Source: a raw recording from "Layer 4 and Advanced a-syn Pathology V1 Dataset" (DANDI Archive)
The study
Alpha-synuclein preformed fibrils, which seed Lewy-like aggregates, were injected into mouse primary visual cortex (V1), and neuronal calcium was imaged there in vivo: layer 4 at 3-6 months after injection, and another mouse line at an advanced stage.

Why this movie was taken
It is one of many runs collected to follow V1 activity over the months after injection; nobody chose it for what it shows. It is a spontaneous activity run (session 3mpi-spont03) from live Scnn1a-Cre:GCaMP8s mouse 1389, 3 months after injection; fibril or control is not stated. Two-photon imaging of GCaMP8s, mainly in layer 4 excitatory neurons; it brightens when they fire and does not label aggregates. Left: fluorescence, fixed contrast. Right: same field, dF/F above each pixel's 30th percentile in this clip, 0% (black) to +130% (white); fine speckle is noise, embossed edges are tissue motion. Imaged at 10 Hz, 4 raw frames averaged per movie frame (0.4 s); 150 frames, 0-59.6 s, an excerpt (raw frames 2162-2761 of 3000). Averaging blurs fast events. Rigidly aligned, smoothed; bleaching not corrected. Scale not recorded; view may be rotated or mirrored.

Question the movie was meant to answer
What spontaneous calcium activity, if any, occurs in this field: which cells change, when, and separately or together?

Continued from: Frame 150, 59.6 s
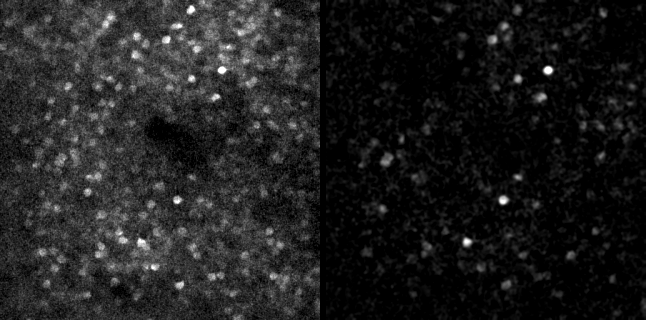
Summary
Layer 4 excitatory neurons receive thalamic input and excite one another under inhibitory control. Spikes admit calcium, GCaMP8s brightens, and the signal falls as calcium is cleared. Over this minute a small, changing minority of somata was strongly active, and activity passed from cell to cell. Some signals lasted under a second; others held for many seconds, probably through repeated spiking, including two upper-field cells from about 19 to 39 s. A different upper-field pair was active from about 53 s. Active cells loosely clustered on the right (19-21 s), in the upper field (34-37 s) and in the lower field (45-48 s). From about 41 to 45 s only about half the usual number of cells were active. Beneath this, the background rose and fell weakly across the whole field, up by about 10% at 10.4 s and down by about 10% at 44.4 s.

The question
Spontaneous activity occurs in many scattered layer 4 somata, mostly at staggered times: different sets at 0.0, 7.6, 28.8, 46.0 and 59.6 s. No field-wide somatic event appeared. After local background was subtracted, 123 active cells were almost uncorrelated on average (mean r about 0.02, slightly above shuffled data), with somewhat higher values for close cells (0.07-0.09 at 12-50 px) than for distant ones (about 0.01). Onsets nevertheless bunched a little more than chance, notably at 46.0 s. Some pairs overlapped closely, including the late upper-field pair, while touching cells often diverged. Cells therefore act mostly separately, with a weak shared part. Some re-enter active periods: the soma below the vessel fired at 48.8, 52.4 and 59.6 s. Averaging over 0.4 s hides fine synchrony, one minute gives few events per cell, and treatment is unstated, so nothing here bears on synuclein.

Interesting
1. Activity durations differ widely, from under a second to over ten seconds. Sustained cells could receive persistent drive or differ in excitability or calcium clearance. I am confident of the range, less so of the cause. Spike inference at 10 Hz over the full run, or targeted recording, would test it.

2. The background moves together in all four quarters of the field, and two other runs from this mouse and one from another show similar or larger dips. In other work V1 neuropil fluctuates coherently over at least 200 µm (PMC5519560), which would fit shared input. The 44.4 s dip, however, was proportionally equal in bright and dim tissue, as a focus or light change would be. Blood-flow effects average only about 1% in one GFP study of layer 2/3 (PMC12119086), so they seem too small alone. The observation is secure, the cause not. Registration traces, pupil and running records and a calcium-independent label would help.

3. Raw brightness does not predict activity. One soma near the top of the field is among the brightest on average yet never rises above about 50% dF/F, while an equally steady-looking one at the left, level with the area just below the vessel, rises by about 80% near 14 s. The quieter cell could have high expression, raised resting calcium, or firing so constant that its baseline is elevated. Visual stimulation, nuclear-filling checks and later sessions could separate these.

